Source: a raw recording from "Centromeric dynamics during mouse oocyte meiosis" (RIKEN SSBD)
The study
The collection holds confocal time-lapses on SUMO, PIAS ligases, Sgo2 and PP2A at centromeres, and on centromeric cohesion, in mouse oocytes in meiosis.

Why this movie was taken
It is one of several recordings of Sgo2+/+ oocytes expressing mNeonGreen-PIAS1(dn)-CENP-C; others express mNeonGreen-CENP-C without PIAS1(dn), presumably as the comparison. PIAS1(dn) is the dominant-negative C350S form of this SUMO ligase, and CENP-C targets the fusion to kinetochores. Left panel: fluorescence, green for the fusion and magenta for H2B-mCherry (chromosomes), a maximum projection of 21 planes 1.2 µm apart, so depth is lost and objects at different heights can overlap. Right panel: transmitted light, middle plane only. Each field is 30 µm wide, 0.068 µm per pixel, so chromosomes can leave the view. 299 frames, about 1.81 min apart, 0 to 538.6 min; the stage at time 0 is not recorded. 48 frames are missing and black. Whole-field jumps are probably re-centring. Images are smoothed, gamma 0.8, with fixed contrast; bleaching is uncorrected, so fading green need not mean loss of the fusion.

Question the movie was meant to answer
When PIAS1(dn) is targeted to kinetochores, how do the chromosomes and the kinetochore signal behave over time during oocyte meiosis?

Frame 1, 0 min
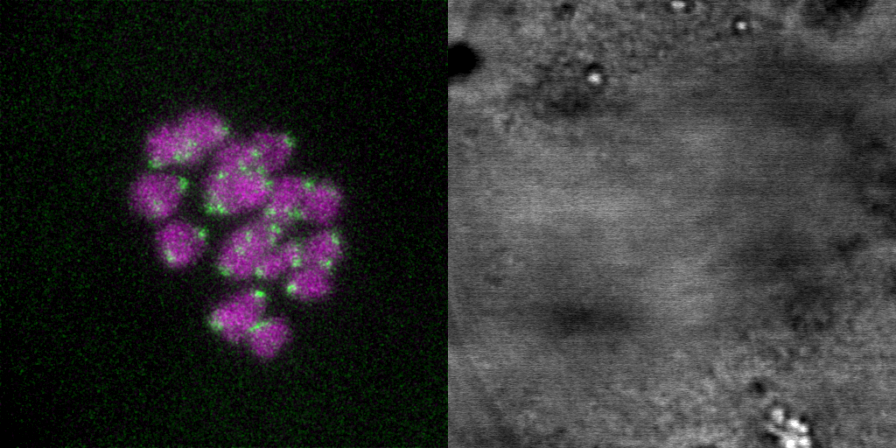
A mouse oocyte in meiosis I must separate homologous chromosomes while keeping sister chromatids paired. It normally carries 20 bivalents, each made of two homologues held together by crossovers and by cohesin along the arms. The two sister kinetochores of each homologue normally act as one unit, so the homologues are pulled to opposite poles. Separase then cuts arm cohesin, while Sgo2-PP2A protects centromeric cohesin until meiosis II. Here CENP-C carries catalytically inactive PIAS1 to the kinetochores, probably competing with the SUMO ligases there. The experiment asks whether chromosome alignment, segregation or centromeric cohesion then changes.

The chromosomes are already condensed into compact, rounded bodies, and the fusion sits in small foci on them, so it has reached kinetochores. Several bodies carry foci at opposite ends, as expected of bivalents whose telocentric homologues point their centromeres outward. The bivalents form a loose cluster with no plate, and their kinetochore axes point in different directions, so the oocyte is probably in prometaphase I, after nuclear envelope breakdown. Transmitted light shows a smooth, granule-poor area around them, consistent with a forming spindle or former nuclear space, though it cannot tell these apart. Overlap in the projection prevents a reliable count.

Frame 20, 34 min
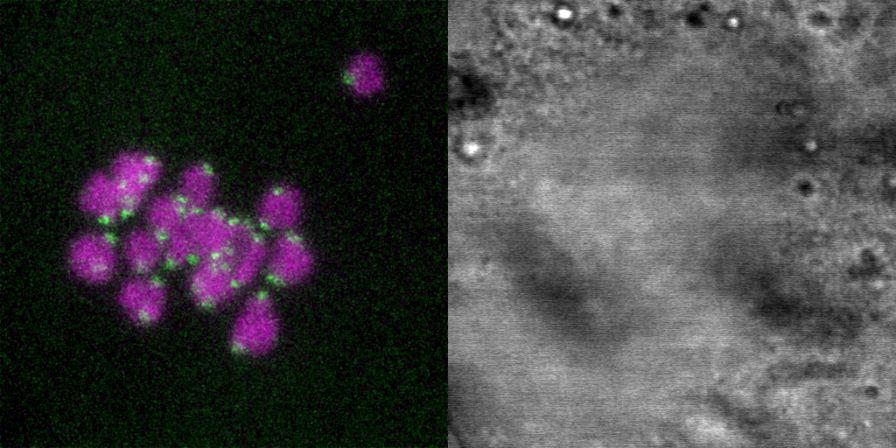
The oocyte still appears to be in prometaphase I: its bivalents keep changing position without forming a plate, and the cluster turns and spreads sideways as some bodies separate at its margins. One chromosome body now lies well outside the group. It appears little more than 1 µm from the cluster's edge at 11 min, stands about 4 µm off by 14 min and 7.5 µm off by 23 min, and then stays roughly that far away. Motor- or microtubule-driven movement, perhaps toward a spindle pole, could explain the displacement, but no spindle is labelled, and the body may have entered from outside the imaged volume. Its foci are visible mainly on one side, so whether it is a bivalent or a univalent remains unclear.

The fusion stays at kinetochores. One outlying bivalent keeps foci at opposite ends and tapers toward the one facing the cluster, probably a sign of pulling there. Misplaced chromosomes also occur in normal prometaphase I, so this one cannot yet be attributed to PIAS1(dn).

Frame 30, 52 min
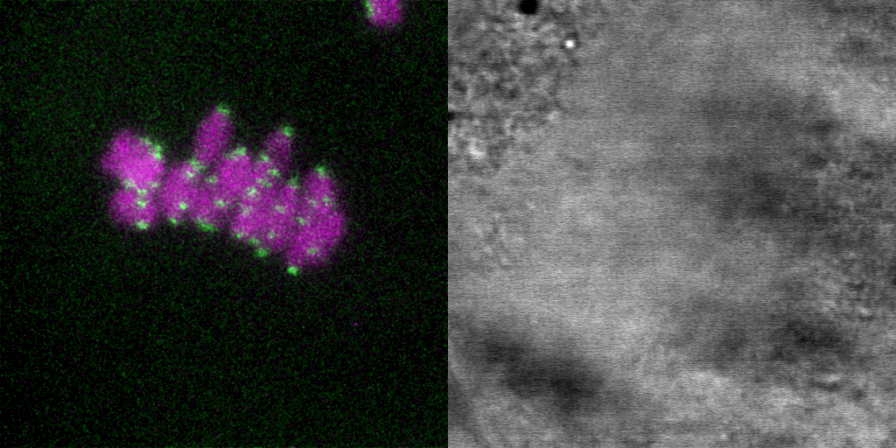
The oocyte is moving from prometaphase I toward a metaphase-like arrangement, as most bivalents gather into an elongated band. By 43 min rows of bivalents are forming, and by 47-52 min the stragglers at the margins have closed in. The group narrows across the band while staying about 16 µm long. Many bivalents now lie side by side across it, with PIAS1(dn)-CENP-C foci along both faces, as expected if homologous kinetochores are being pulled toward opposite poles. Several are elongated, notably two projecting from one face with kinetochores at their tips, which suggests tension resisted by crossovers and arm cohesion. The plate is still uneven, and foci within it may be overlapping or not yet bioriented.

The isolated chromosome does not join; it remains over 10 µm from its nearest neighbour, on the side of the band where one pole would lie. It is probably near that pole. The fusion therefore permits substantial alignment, but whether it causes this failure remains open.

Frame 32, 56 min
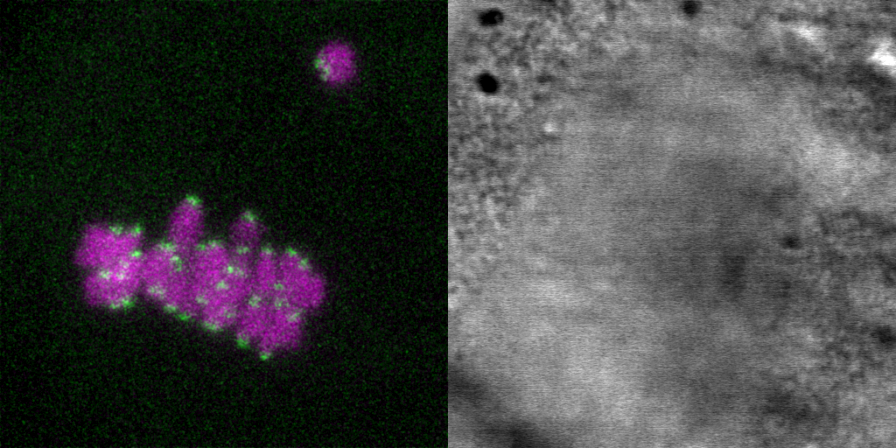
The oocyte holds its metaphase-like arrangement, with no sign of anaphase: the homologues remain joined and the band stays about 16 µm long. Chromosomes and nearby cytoplasmic granules shift together, so most of the displacement is drift or re-centring rather than transport on the spindle. The two projecting bivalents still have not settled into the plate. One stands out further at 54 min, showing PIAS1(dn)-CENP-C foci at both ends, then sits closer to the band by 56 min. It may be moving back and forth under unequal pulls, though tilt in the projection could look similar.

The isolated chromosome is now fully in view and no nearer to the plate. It is round rather than stretched, with several foci on one flank, so it shows no sign of bipolar tension. That would suit a univalent, or a bivalent with both homologous kinetochores facing the same way; an unresolved second set of foci remains possible.

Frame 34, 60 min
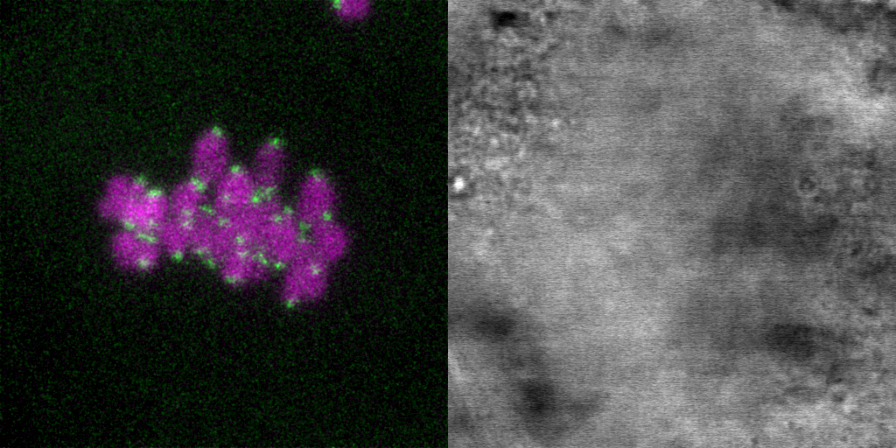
The oocyte remains in meiosis I without anaphase, but its alignment becomes less even: individual bivalents shift along the probable pole-to-pole direction while the band keeps its length of about 16 µm. The second projecting bivalent, closer to the band at 56 min, stands out again by 58 min and stays out. The PIAS1(dn)-CENP-C foci at its tip and apparent base are now about 3.7 µm apart rather than 2.4 µm. This fits renewed pulling against intact crossovers and arm cohesion, and supports back-and-forth movement, though the projection could hide a change in tilt. By 60 min a bivalent near one end also projects toward the isolated chromosome, while its neighbour extends the opposite way, so the plate is still being adjusted.

The isolated chromosome remains about 16 µm from the band's centre. Both shift together toward the edge of view, so its partial exit reflects a whole-field shift rather than further escape.

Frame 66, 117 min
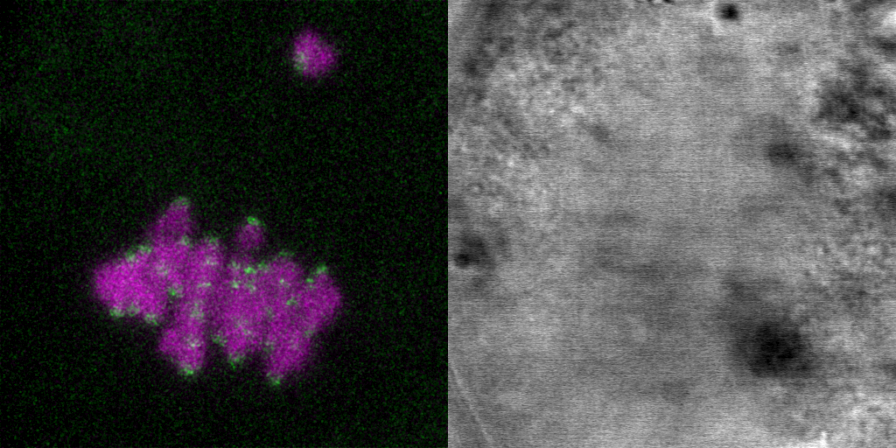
The oocyte stays in meiosis I without anaphase for almost another hour, and its bivalents fail to settle into a stable plate. By 69 min one projecting bivalent has moved in against a more compact band, but by 80 min bivalents stand out on both faces, and the spread along the probable spindle axis grows from about 11 to 14 µm. At 108 min one projecting bivalent has PIAS1(dn)-CENP-C foci about 4.4 µm apart, so homologues still appear to be pulled against intact linkages. The band is somewhat tighter by 117 min, yet stays about 16 µm long with bivalents still protruding. "Metaphase-like" was therefore too advanced; late prometaphase fits better. Unstable or unequal kinetochore attachments could explain this, as could ordinary prometaphase oscillation.

The isolated chromosome returns to view about 17 µm from the band's centre, essentially unchanged. It remains rounded with faint foci on one flank, so it still shows no sign of bipolar tension or congression. Without the comparison oocytes, neither defect can be assigned to PIAS1(dn).

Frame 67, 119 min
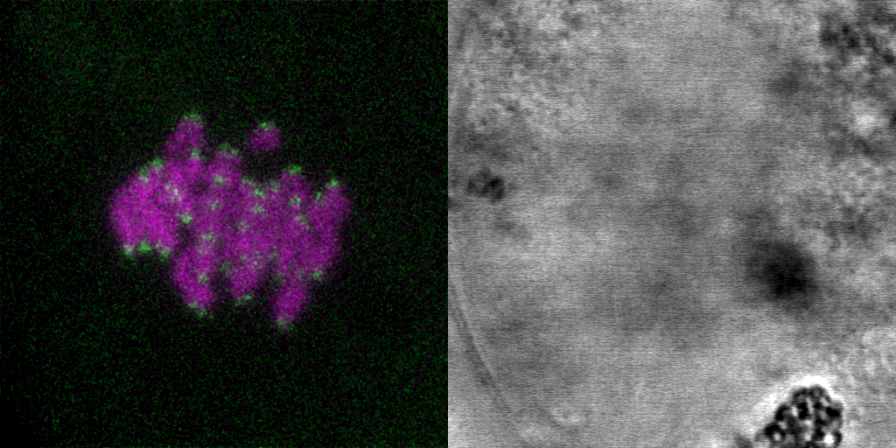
The oocyte is probably beginning anaphase I, because one bivalent already appears to have come apart. The smaller of the two projecting bivalents was joined to the band by a dim chromatin neck at 116-117 min. Its outer end now stands clear of the band across a gap of nearly 2 µm, where H2B falls to background, with a PIAS1(dn)-CENP-C focus at its outer tip. It is probably a homologue whose arm cohesin has just been cut, although a stretched link too faint to detect remains possible.

The other bivalents still hold together, but many extend further along the probable spindle axis within this single time step. The overall spread grows from about 12 to 14 µm, while the band stays about 16-17 µm long. At one end of the band, foci on opposite faces move from roughly 4.5 to 5.5 µm apart, and bivalents on both faces protrude more sharply. The spread was similar at 80 min, and a tilt of the spindle could also lengthen the projection, so the gap is stronger evidence of onset than the stretching.

The isolated chromosome is no longer visible because the field has shifted by about 5 µm, enough to place its last position outside the view; its absence does not mean that it congressed.

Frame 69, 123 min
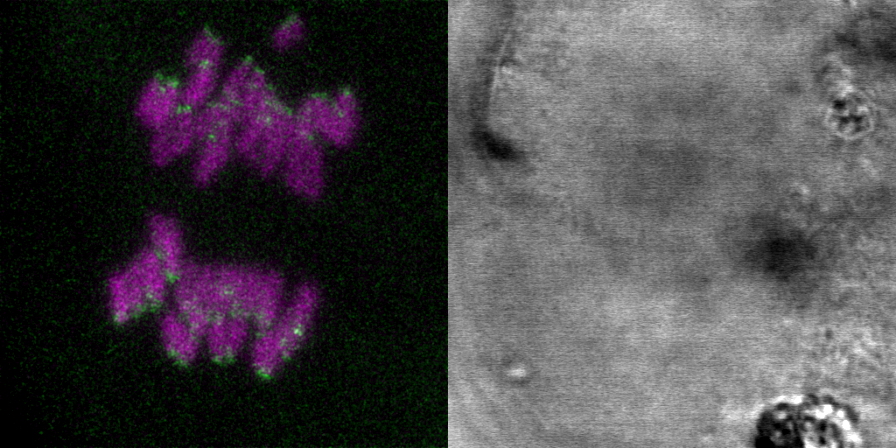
The oocyte completes homologue separation of anaphase I: the homologues move to opposite sides within about 4 min. By 121 min a gap opens through part of the band while chromatin still spans the rest; by 123 min two sets lie fully apart, with no visible bridge. At one end of the band, PIAS1(dn)-CENP-C foci on opposite faces go from about 5.5 to 10 to 16 µm apart. Many foci lead poleward with arms trailing inward, as expected for telocentric chromosomes. The body already detached at 119 min stays ahead of one set, its one-sided focus leading, as an early-released homologue would. Separase has probably cut arm cohesin and freed the crossovers, not quite simultaneously in all bivalents.

The fusion therefore does not block homologue separation. Whether sister centromeres stay joined cannot be judged from these overlapping foci. The isolated chromosome remains unseen; if still unaligned, it did not prevent anaphase. That is known in normal mouse oocytes, whose checkpoint responds only weakly to one or a few misaligned chromosomes in meiosis I (PMC3898714).

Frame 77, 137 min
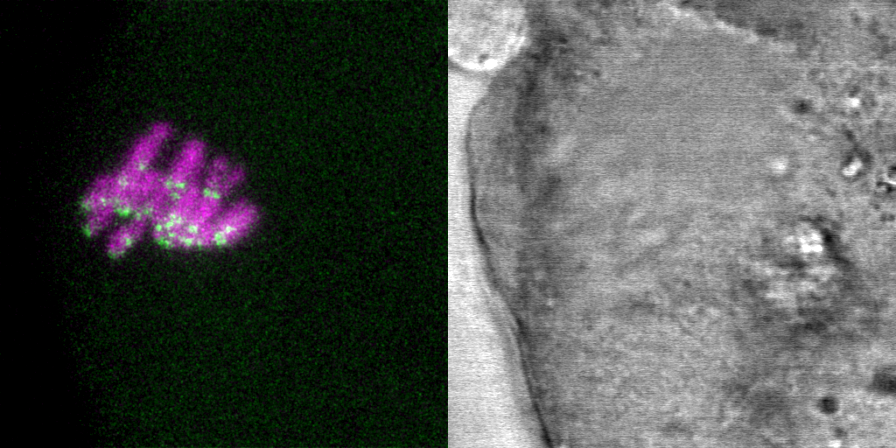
The oocyte completes the main chromosome movement of anaphase I and probably enters telophase. The two sets go from about 12 to 22 µm apart between centres by 132 min, too far for the poleward step alone, so spindle elongation probably contributes. The other set then leaves the view. From 128 min a granular line crosses midway between the sets and looks shorter by 136 min. It is probably the spindle midzone being compacted, though an ingressing membrane is possible. At 137 min the remaining set lies a few micrometres beneath a bulging cortex, but completed cytokinesis and polar body identity are not established.

Two chromosomes that trailed this set, kinetochores leading, rejoin it by about 136 min, and the set packs from about 14 to 12 µm wide. PIAS1(dn)-CENP-C now resolves as close pairs, about 0.8 µm apart, on some single chromosomes. These are probably sister kinetochores individualizing while sisters stay together, with no sign of wholesale sister separation, though overlap hides many.

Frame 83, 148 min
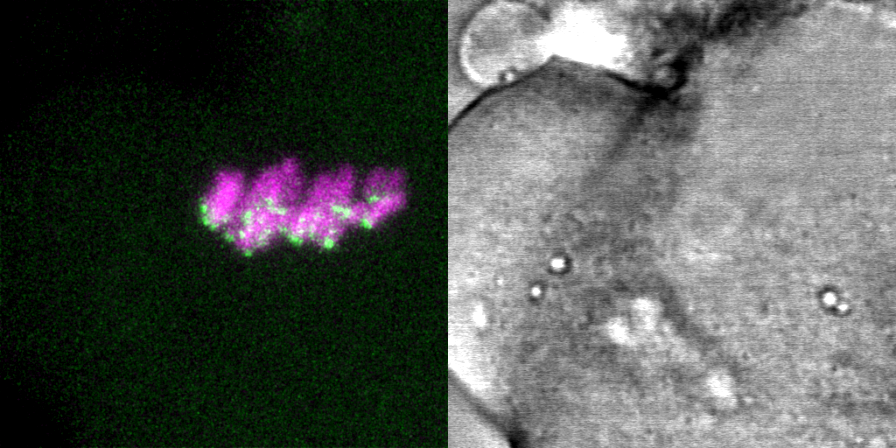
The oocyte is probably starting cytokinesis. From 143 min the cortex indents beside the arm-facing side of this chromosome set, near the level of the earlier midzone line, and by 148 min the notch is a sharp cleft with a dark line running inward. This is probably actomyosin contraction around the spindle midzone. Cortex next to the set bulges at the same time, slowly until 145 min and then fast: the gap between the set's edge and the membrane grows from about 4 µm to over 13 µm. Cytoplasm pushed from the contracting region could inflate this lobe. Neither a closed furrow nor a polar body is established.

The set flattens from about 9 to 7 µm deep and widens again to about 14 µm, so its earlier packing was not lasting, although rotation may contribute. The chromosomes remain condensed rods, with PIAS1(dn)-CENP-C concentrated toward the face opposite the arms. Some foci still form close pairs, again with no sign of wholesale sister separation.

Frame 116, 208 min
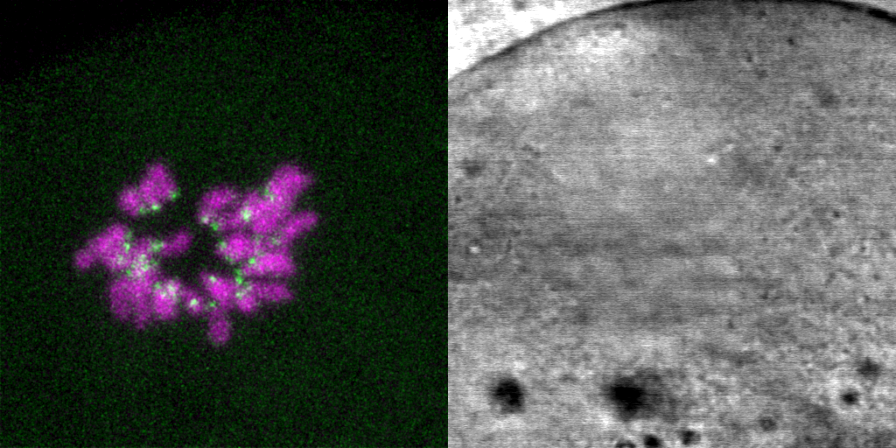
The oocyte is probably passing into meiosis II and building a new spindle among its chromosomes. They stay condensed, without a visible decondensed nucleus, as expected because mouse oocytes go from meiosis I to II without S phase. From 159 to 168 min a gap opens inside the set. It closes as the set compacts to about 12 by 11 µm by 188 min, then the chromosomes spread quickly, reaching about 16 by 12 µm at 208 min around open central spaces.

The chromosomes also reorient: many PIAS1(dn)-CENP-C foci leave the one-sided face seen until 177 min and, by 199 min, line the interior with arms pointing outward. Microtubules growing in the centre could capture kinetochores and push arms out, though an end-on view of the set could contribute. Close foci pairs persist, with no sign of wholesale sister separation.

The cleft is gone from view by 159 min and the cortex later looks smoothly domed; completed, regressed and out-of-plane furrows remain indistinguishable, so polar body formation is unproven.

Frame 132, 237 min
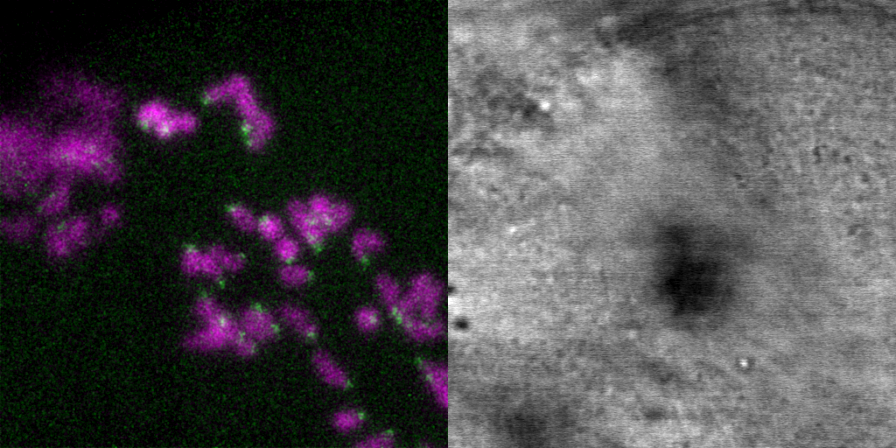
The oocyte's chromosomes lose their compact meiosis II arrangement and scatter. Until 217 min they stay in an enlarging ring, about 16 by 15 µm, with PIAS1(dn)-CENP-C foci leading inward and arms outward, which supports kinetochore capture by a growing central spindle. Between 217 and 228 min they disperse rapidly, reaching about 25 µm across. By 231 min they span about 31 µm, and some leave the view by 237 min. Spindle elongation with poorly balanced kinetochore attachments could spread them this way, and no plate forms.

Many isolated bodies are now small rods with one focus or a close pair at one end. At 231 min roughly 25 rods can be told apart, more than the 20 dyads that a normal anaphase I leaves. Some are therefore probably single chromatids, so sister separation, which earlier notes found no sign of, is now a real possibility. The count is not decisive: overlap hides some rods, and a V-shaped dyad with splayed arms is counted twice.

A second, blurred chromatin mass with few visible foci is visible beside them by 228 min. It is probably the other anaphase I set, but whether it lies in a polar body or shared cytoplasm remains unclear.

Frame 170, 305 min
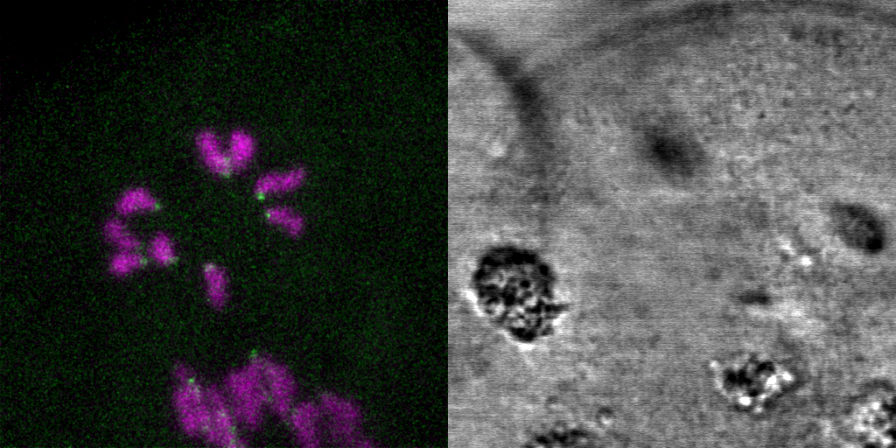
The oocyte remains in a disordered prometaphase II-like state: its scattered chromosomes partly regroup, but into two separate groups rather than one plate. By 260 min most bodies gather in a cluster about 12 µm wide, with a smaller group and stragglers apart from it. By 305 min about eight rods form an open ring some 13 µm across, while the larger cluster lies partly out of view. Many ring chromosomes point PIAS1(dn)-CENP-C foci inward and arms outward, probably reflecting microtubules converging on an unlabelled pole or small aster. Sustained biorientation is not evident.

Several isolated rods show one terminal focus, which strengthens the case that some sisters have separated. One V-shaped pair still meets near a focus, as in an intact dyad, so any loss of centromeric cohesion appears incomplete; unresolved double foci remain possible.

From 244 min a curved boundary separates the blurred second chromatin mass from most of the other chromosomes, and by 262 min it traces much of a rounded outline. This favours a polar body. However, at 255-262 min a few sharply focused chromosomes project inside that outline before taking places in the ring. They may lie above or below the polar body in depth, or the two compartments may still communicate, so closure remains unproven.

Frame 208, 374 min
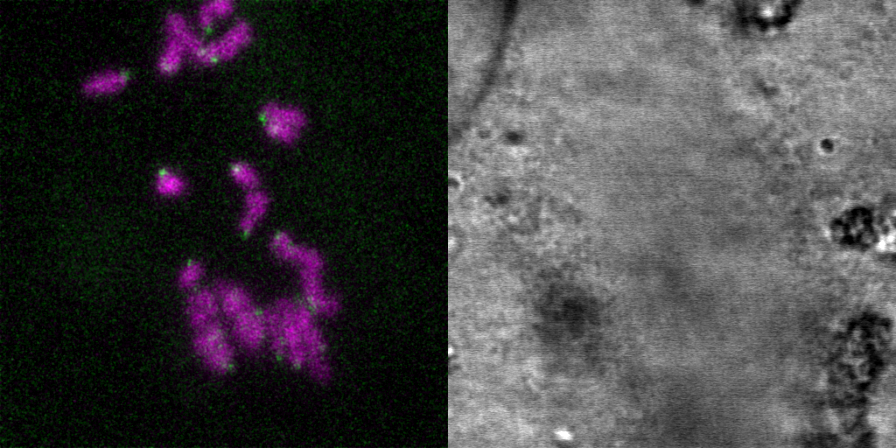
The oocyte briefly builds a plate-like array and then loses it. By 340 min the larger group lines up as parallel rods, tightening by 351 min into a band about 10 by 7 µm with PIAS1(dn)-CENP-C foci on both faces, which suggests opposing pulls. The smaller group stays about 17 µm away as an open ring, foci inward, probably around a spindle pole. Beyond the band's other face about five more bodies lie apart at 343-345 min, some 6-9 µm from its centre, so chromosomes are stranded on both sides. Granule-poor cytoplasm between band and ring fits one shared spindle. From 356-363 min the ring breaks up, rods jut from the band, and by 374 min several lie in the gap between groups. Attachments therefore seem unable to hold alignment; no coordinated anaphase is visible.

Cohesion looks uneven. What appears to be the V-shaped pair opens widely by 329-340 min yet still meets at its foci, as a dyad would. Another pair, overlapping at 320 min, lies end to end by 322 min and about 5 µm apart by 340 min, either sisters separating or a chance contact ending. Many rods with one terminal focus still resemble single chromatids, but this remains unproven.

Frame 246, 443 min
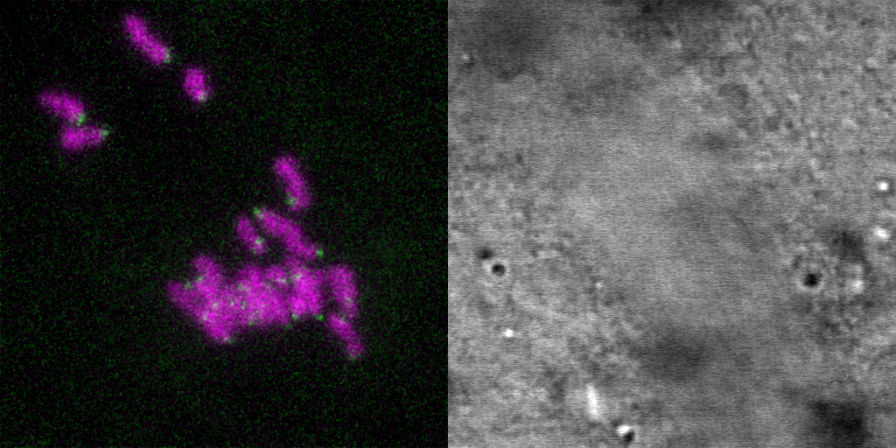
The oocyte rebuilds a larger plate-like array in prometaphase II, though it remains incomplete. The smaller polar group largely dissolves: by 385 min several rods lie in the gap, and by 398 min many crowd onto the band. At 408 min the band is about 14 µm long, and only four rods are visible away from it. Some rods in transit keep their PIAS1(dn)-CENP-C focus facing the opposite way, arms toward the band, so chromokinesin-like pushing on arms may help. The earlier collapse was therefore partly reversible.

The band is narrower by 443 min, but three bodies stand off its inner face and four rods remain near the probable pole. One stray body has foci at opposite ends, about 5 µm apart. A telocentric dyad with joined centromeres would not look like this, so sisters with parted centromeres or two overlapping chromatids are likelier. Single chromatids would biorient poorly, which could explain the unstable alignment. No anaphase is visible, as expected of unfertilized oocytes, which normally arrest in metaphase II.

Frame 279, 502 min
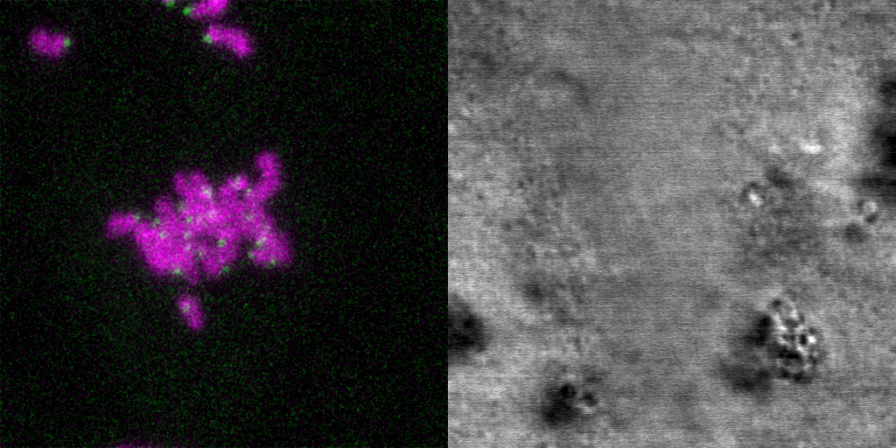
The oocyte fails to hold its plate again, cycling between ordered and disordered prometaphase II-like states without a coordinated anaphase. By 452 min the band loosens into distinct rods, and through most of the interval a short chain of rods projects from it toward the polar group. The band regains a denser core by 483 min, opens again by 492 min, and at 502 min is an irregular cluster about 12 by 8 µm with no clear two-faced kinetochore arrangement and a rod beyond its far side.

This chain replenishes the polar group. At 466 min the body at its tip stands clear, and by 474 min it has become the fifth member of a group of four. At 483 min the chain ends in a V-shaped pair, with one PIAS1(dn)-CENP-C focus at a free tip and another near the junction with the band. By 486 min the two rods lie end to end with foci facing opposite ways; by 488 min they have parted. One joins the polar group, focus leading, and the six later fan around a common centre, foci inward, while its partner stays at the band. Whether they were sisters or touching neighbours is not recorded, but they behave as two independently pulled chromatids. Single chromatids cannot be held under opposing pulls, and in mouse oocytes made to contain only chromatids they move from one end of the spindle to the other (PMC3898714). That would explain the repeated plate loss, though sister separation and its link to PIAS1(dn) remain unproven.

